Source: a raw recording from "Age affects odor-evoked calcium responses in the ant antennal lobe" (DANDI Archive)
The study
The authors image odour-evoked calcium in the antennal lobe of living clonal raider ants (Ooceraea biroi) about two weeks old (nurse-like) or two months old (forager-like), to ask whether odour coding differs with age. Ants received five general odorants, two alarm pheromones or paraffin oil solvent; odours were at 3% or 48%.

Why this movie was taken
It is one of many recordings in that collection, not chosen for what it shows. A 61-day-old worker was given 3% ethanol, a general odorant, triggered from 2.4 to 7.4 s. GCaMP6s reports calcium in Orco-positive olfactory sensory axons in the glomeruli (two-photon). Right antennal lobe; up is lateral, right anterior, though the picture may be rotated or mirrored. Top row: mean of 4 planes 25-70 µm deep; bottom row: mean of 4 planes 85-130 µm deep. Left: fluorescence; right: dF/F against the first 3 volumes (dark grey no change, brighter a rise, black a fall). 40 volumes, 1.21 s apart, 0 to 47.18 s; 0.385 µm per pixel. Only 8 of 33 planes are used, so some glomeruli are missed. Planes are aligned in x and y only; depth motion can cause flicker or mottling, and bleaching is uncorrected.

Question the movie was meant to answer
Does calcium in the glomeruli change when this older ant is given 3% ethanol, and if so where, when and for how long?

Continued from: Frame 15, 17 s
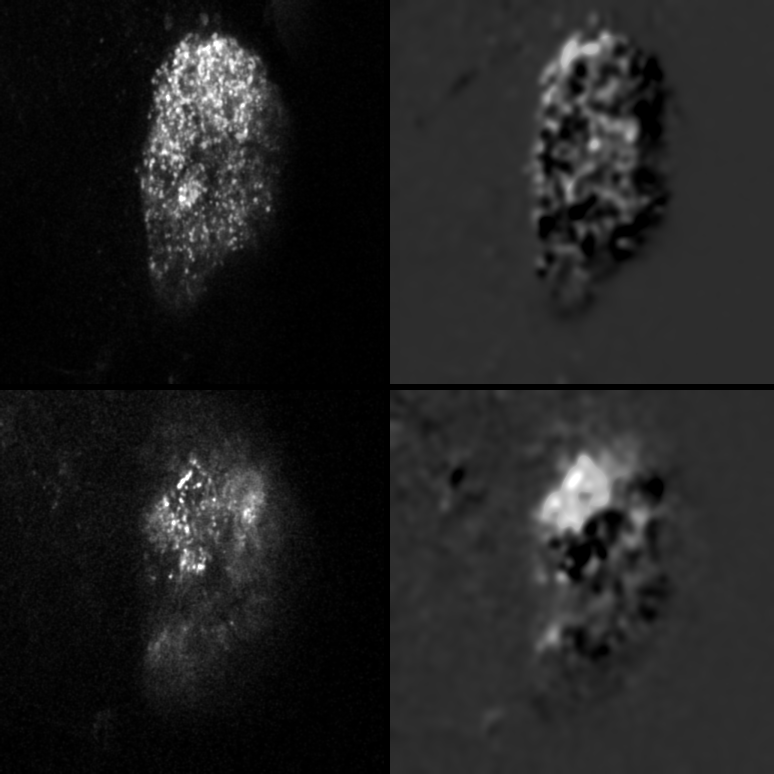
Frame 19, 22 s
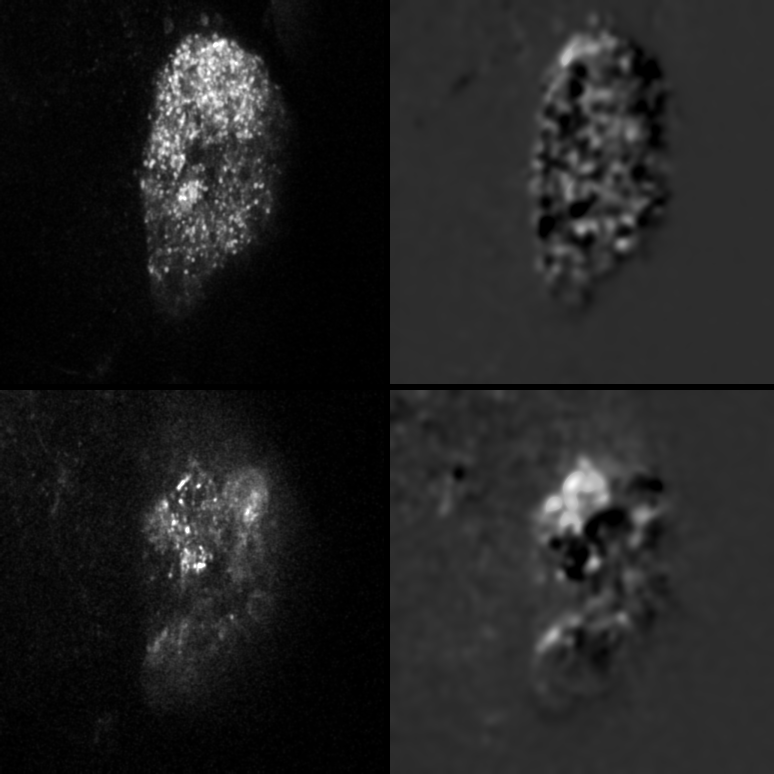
The antennal lobe holds its displaced position until about 21 s, then relaxes partway toward baseline depth at 22 s, almost 15 s after the odour ended. The deep terminals lateral to the axon focus keep a nearly unchanged GCaMP6s rise through the hold, which argues against the single brief burst I allowed at 17 s. The rise then shrinks into an arc and separate spots, the curved row of terminals dims, and the haze beyond the lobe recedes. The dark fall beside it persists, so the return is smaller than at 16 s.

Other regions shift with it. A rounded posteromedial outline, probably a glomerulus, emerges with a rise along its rim and little or a fall inside. In the shallow lobe the terminal-poor core reopens, while the lateral rise and anterior falls weaken. Calcium decay could contribute to the deep dimming, but this joint change fits partial recoil better. No glomerulus shows a rise attributable to ethanol.

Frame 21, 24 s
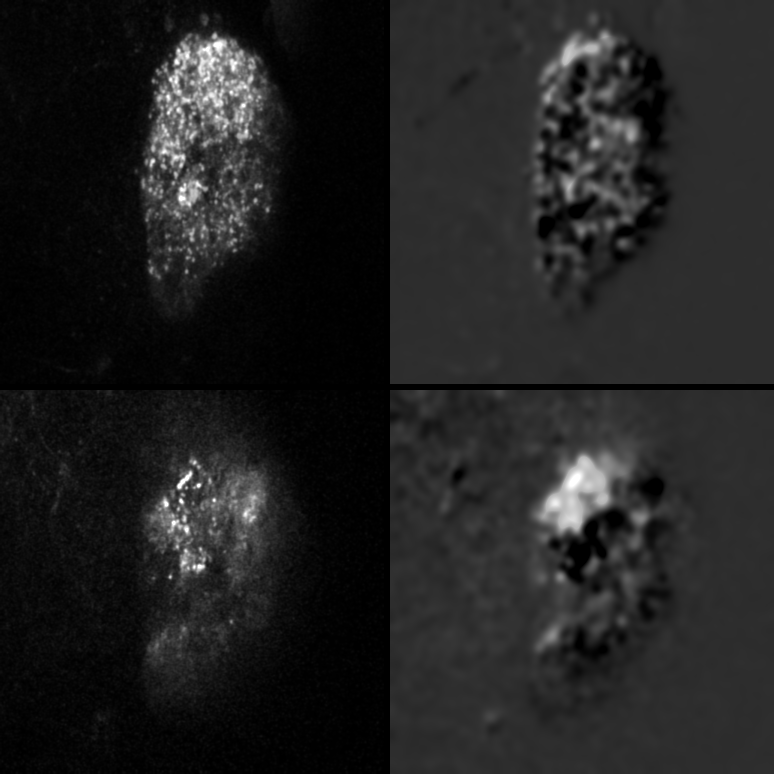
The antennal lobe slides back toward its displaced position, undoing the partial recoil of 22 s in two steps, most of it by 23 s. In the deep planes, the arc and separate spots lateral to the axon focus merge into one solid GCaMP6s rise. The short, bright row of terminals sharpens within it and haze returns beyond the lobe, while falls persist across the axon focus. Renewed firing could brighten these terminals, but distant structures change too: the anterolateral fall becomes larger and rounder, and the rounded posteromedial outline fades, leaving a short streak of rise beside new falls. Shallower tissue probably re-enters the planes, as at 17 s, though more gradually.

In the shallow lobe, the compact glomerulus becomes rounder and more distinct without a filling rise, and falls deepen along the anterior edge. A loose patch of rises gathers anteriorly, but it has no glomerular outline. Nearly 17 s after odour offset, nothing here can be credited to ethanol.

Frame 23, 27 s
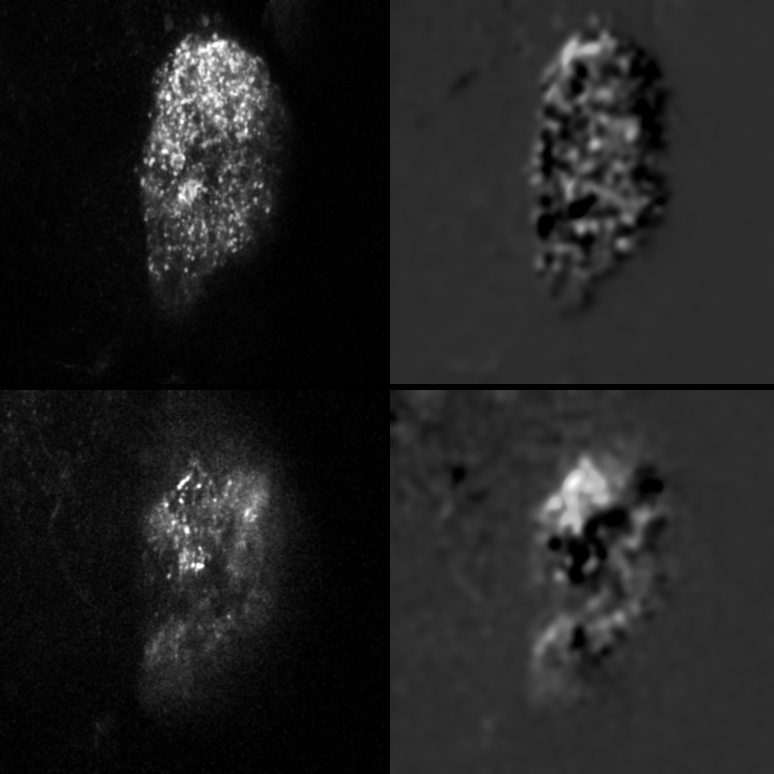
The antennal lobe begins to ease from its displaced position at 25 s and recoils further at 27 s, about 19 s after the odour ended, echoing 22 s but more weakly. In the deep planes, the GCaMP6s rise lateral to the axon focus thins into a curved band as haze beyond the lobe recedes, yet its short, bright row of terminals remains. Falls persist across the focus.

The medial lobe changes more. Falls along its anterior margin lift into a chain of modest rises running posteromedially, where a rounded outline re-emerges, brightest along its rim. Delayed sensory firing could raise calcium there, but this outline also appeared with the 22 s recoil, so it probably marks a glomerulus re-entering focus. The uneven change suggests that the lobe tilts or deforms.

In the shallow lobe, the compact glomerulus becomes looser and less distinct while a neighbouring posterolateral cluster sharpens, again without a filling rise. The chain's recurrence further weakens the 6 s candidate as an ethanol response.

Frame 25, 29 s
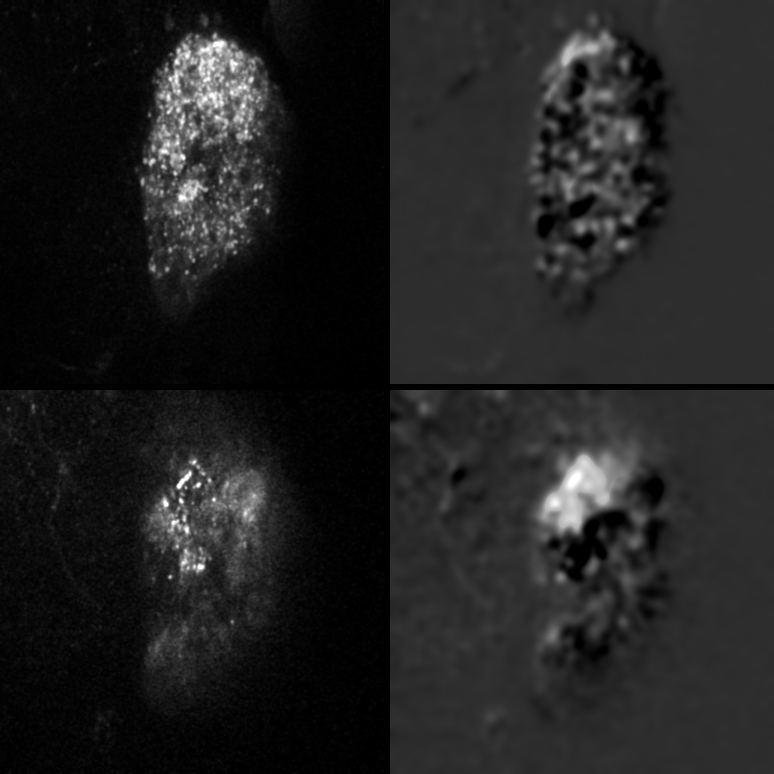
The antennal lobe slides back toward its displaced position in two steps, undoing the 27 s recoil by about 21.6 s after the odour ended. In the deep planes, the curved band of GCaMP6s rise lateral to the axon focus refills and spreads posteriorly, and haze returns beyond the lobe. Meanwhile, the medial chain breaks up and the rounded posteromedial outline blurs, its rises largely replaced by falls. Firing in one set of axons and silencing in another could produce opposite changes, but new puncta also appear beside the short row of terminals and the anterolateral neuropil rounds up, as at 23-24 s. Re-entry of shallower tissue remains the better explanation.

The shallow lobe barely changes: its compact glomerulus, lateral rise and anterior falls keep nearly the same pattern. The movement is therefore uneven with depth, supporting tilt or deformation over a rigid shift. Neither depth shows a rise attributable to ethanol.

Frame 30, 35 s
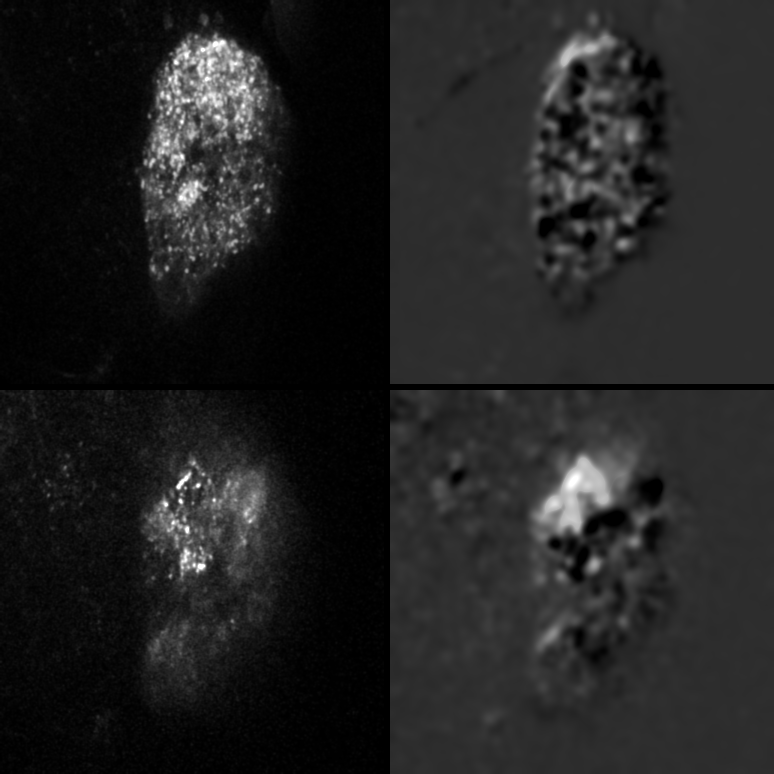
The antennal lobe holds its displaced position until about 31 s, then eases slightly back toward baseline depth by 34 s and partly slips back at 35 s, about 28 s after the odour ended. In the deep planes, the GCaMP6s rise lateral to the axon focus thins into an arch with a stem, then partly refills, while its short, bright row of terminals stays in place throughout. Falling calcium could thin the rise, but the falls across the focus break up too, and some posteromedial falls lift into small rises. A thin process posterior to the lobe also fades as scattered puncta appear there. Opposite signals shrinking together, with changes outside the lobe, fit a small depth drift.

The shallow terminals keep nearly the same mosaic, and the compact glomerulus does not fill. The swing is smaller than those of the first 20 s, but the tissue remains well away from its baseline position. No late ethanol response is evident.

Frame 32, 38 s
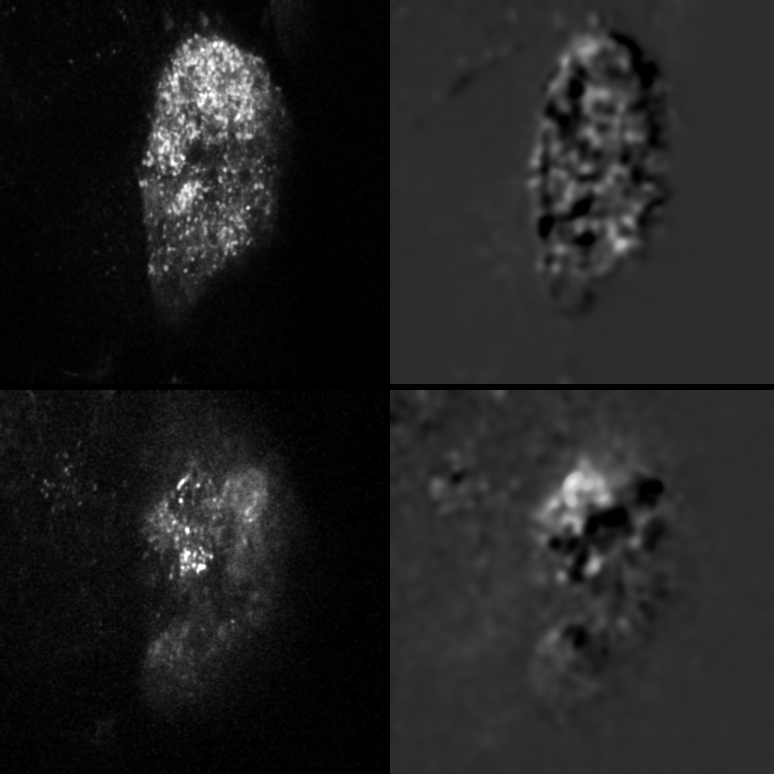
The antennal lobe holds its position until about 36 s, then recoils partway toward baseline depth by 38 s, some 30 s after the odour ended. In the deep planes, the GCaMP6s rise lateral to the axon focus weakens and breaks into a hook and separate patches. The short row of terminals shrinks, the haze beyond the lobe recedes, and the axon focus gathers into a tighter cluster. Waning calcium could dim the rise, but the anterolateral neuropil also takes on a clearer rounded outline and the posteromedial falls contract to one spot, so a change of depth explains more.

The shallow lobe moves with it, as at 16 s: the terminal-poor core widens and the compact glomerulus lengthens. The lateral-rim rise falls to about half while falls deepen along the anterolateral edge. A small anteromedial rise brightens to about the level it reached at 6 s, in a similar arrangement of terminals, but fills no glomerulus. Its return so long after ethanol suggests that the shallow medial rise at 6 s also came from position rather than odour.

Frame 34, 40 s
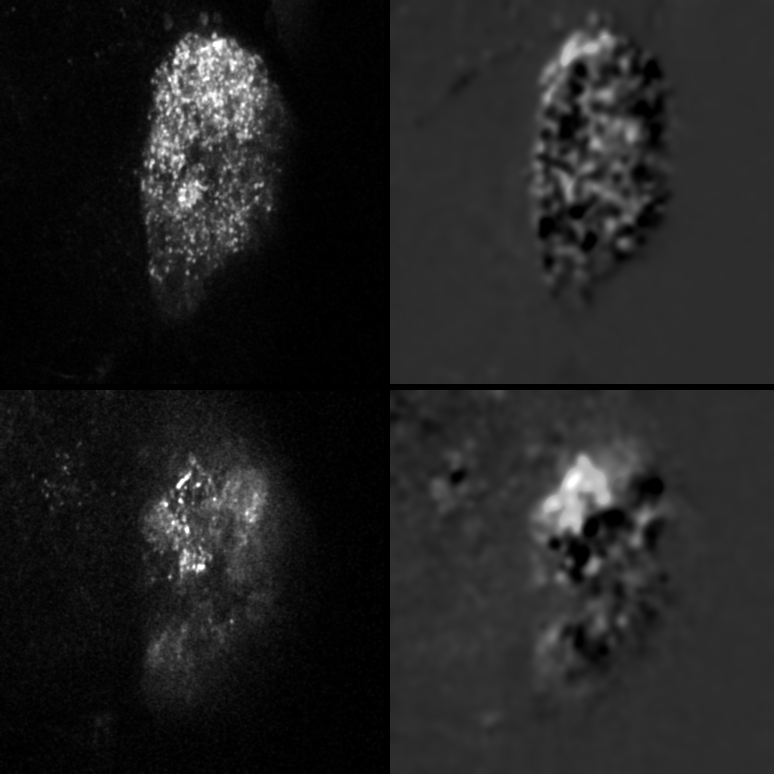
The antennal lobe slides back toward its displaced position in two steps, undoing the 38 s recoil by about 32.5 s after the odour ended. In the deep planes, the hook and patches of GCaMP6s rise lateral to the axon focus join by 39 s, then brighten into a solid arch with a stem, much like the 35 s shape. The short row of terminals lengthens, haze returns beyond the lobe, and the axon focus loosens as posteromedial falls spread again. Renewed firing could brighten the arch, but its recovery of an earlier shape along with the surrounding anatomy better fits the same shallower tissue re-entering these planes.

The shallow lobe moves with it: the terminal-poor core narrows, the compact glomerulus shortens and rounds without a filling rise, and the rise along the posterolateral rim returns while the anteromedial rise fades. The lobe thus seems to shuttle between similar positions, perhaps driven by body or muscle movement. Nothing here can be credited to ethanol.

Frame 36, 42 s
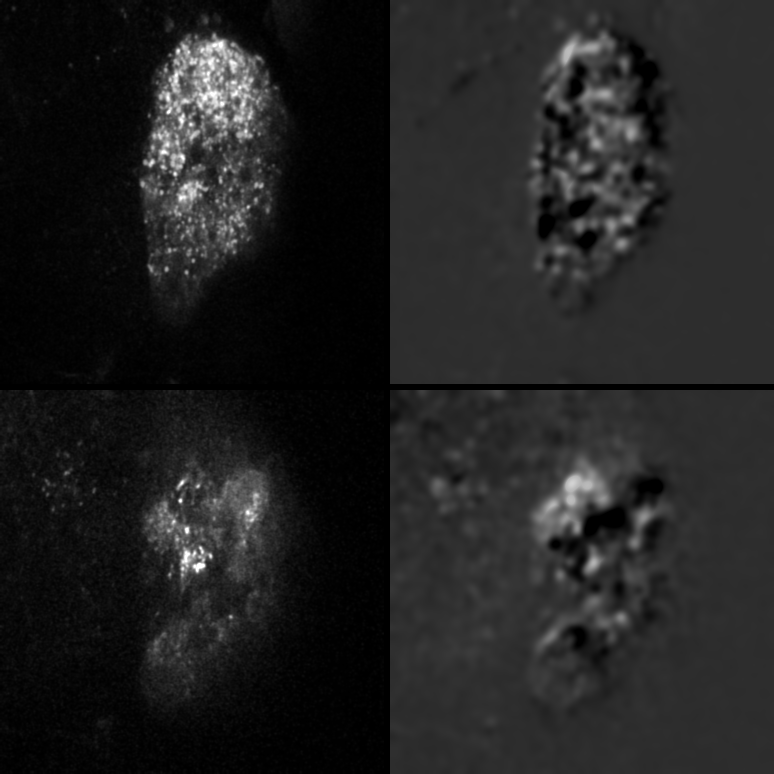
The antennal lobe eases back toward baseline depth over two volumes, about 35 s after the odour ended, repeating the recoils of 27 and 38 s but going further in the deep planes. There the GCaMP6s rise lateral to the axon focus dims at 41 s, then breaks into separate spots by 42 s, its weakest state since 16 s, as the short row of terminals splits up and haze beyond the lobe recedes. GCaMP6s could fade this fast once firing stopped, so speed alone does not decide. However, the axon focus gathers into a tighter cluster, the anterolateral neuropil regains a rounded outline, and the posteromedial falls shrink within a rounded rim, probably the glomerulus seen at 22 and 27 s. Calcium decay would not reshape these regions.

In the shallow lobe, the compact glomerulus loosens while a rounded cluster posterolateral to it sharpens, as at 27 s, and the lateral-rim rise weakens. The same outlines keep returning with each recoil, which strengthens the displacement reading and leaves no rise attributable to ethanol.

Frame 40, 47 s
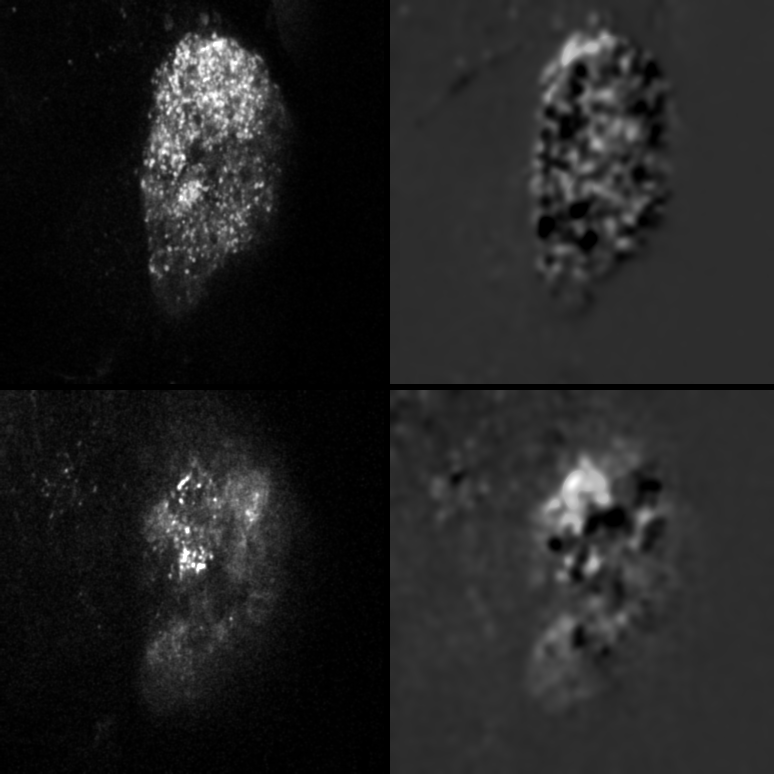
The antennal lobe holds its partial recoil to 45 s, and the structures that made the best ethanol candidate at 6 s come back with it. In the deep medial planes, the chain of rises and the anteromedial ring reappear at 44-45 s, 36 to 37 s after the odour ended, with the same outlines and much the same surrounding anatomy as at 6 s. No odour accompanies them, so ring and chain probably mark glomeruli entering focus. They are dimmer than at 6 s, about 20% and 40% above baseline instead of 55% and 63%, so a small calcium increment during the pulse is not excluded.

The lobe then jumps back toward its displaced position at 46 s and largely stays there. Separate spots lateral to the axon focus merge within one volume into a strong GCaMP6s arch, while the ring and most of the chain fade, recovering only partly at 47 s. A spontaneous burst could brighten axons this fast, but the short row of terminals lengthens again, haze returns anterolaterally, and the anterolateral neuropil loses its crisp outline. In the shallow lobe, the compact glomerulus rounds up and the posterolateral rim rise strengthens. This repeats the 40 s return, so re-entering tissue explains more.

The recording ends without a glomerular rise that can be assigned to 3% ethanol. That is not proof of silence: movement during the pulse could hide a weak or brief response, and most planes are not shown.

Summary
Orco-positive sensory axons carry odour signals from the antenna to glomeruli, where calcium entry at their terminals drives transmitter release onto lobe neurons. GCaMP6s reports that calcium, but only while the same terminals stay in the imaged planes. Here the antennal lobe moved repeatedly. It was already unsettled at 0-2 s, shifted abruptly at 4 s, and at 7-8 s probably brought deeper tissue into view, with widespread falls and sharper or hollow glomerular outlines; the shallow lobe was displaced by almost 5 µm. At 10 s the deep lobe rebounded while the shallow lobe lagged. From 11 s it mostly held a displaced position, in which new terminals lateral to the deep axon focus gave a strong rise. Partial recoils, clearest at 16, 22, 27, 38 and 42-45 s, weakened that rise and restored earlier anatomy; returns at 17, 23-24, 28-29, 40 and 46 s brought it back. Firing may contribute, but joint changes in rises, falls and anatomy fit displacement better. The lobe never stably regained its baseline position.

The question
This movie does not answer the question clearly. I found no glomerulus whose calcium rise can be assigned to 3% ethanol, so neither a location nor a duration can be given. The deep lateral rise at 4-5 s had suitable timing, but appeared with new anatomy and recurred, often larger, long after odour offset (11, 17, 29, 47 s). The best candidate was the deep posteromedial chain, which grew from 4 to 6 s and ended in an anteromedial ring. It was lost as the tissue moved at 7-8 s, and returned with the same outlines at 44-45 s without odour, though dimmer. In another recording from this ant, the same ring was already visible before propionic acid was given. In a steadier 3% ethanol recording from it, this region showed no sustained rise. The falls at 7-8 s cannot be read as inhibition either. A weak or brief response remains possible, because movement coincided with the pulse, the baseline itself moved and most planes are missing.

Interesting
1. The lobe shuttled between similar positions, often every 4-7 s, with its largest swings around the odour pulse. A similar collapse followed propionic acid in this ant, a little later, but none accompanied its other ethanol trial, so ethanol does not reliably provoke it. The movement is fairly certain; body or muscle movement as its cause is a guess. Faster volumes with simultaneous body video, and paraffin oil trials, would test it.

2. The deep chain and ring look alike at 6 s and 44-45 s, but were brighter during the odour (about 55-63% above baseline, then 17-40%). This could be a small calcium rise or an imperfect match of depth, since the whole lobe was brighter at 6 s. My confidence in a calcium change is low. A calcium-insensitive red marker in the same axons and three-dimensional alignment could separate them.

3. Some probable glomeruli appear as rims around dimmer centres (the compact shallow one at 8 s, the deep anteromedial one at 6 and 44-45 s). Sensory terminals may concentrate at the rim, as in honeybees (PMC4148592). I am moderately sure of the outlines, less of the arrangement. Fixed-tissue stacks with axonal and synaptic labels would test it.

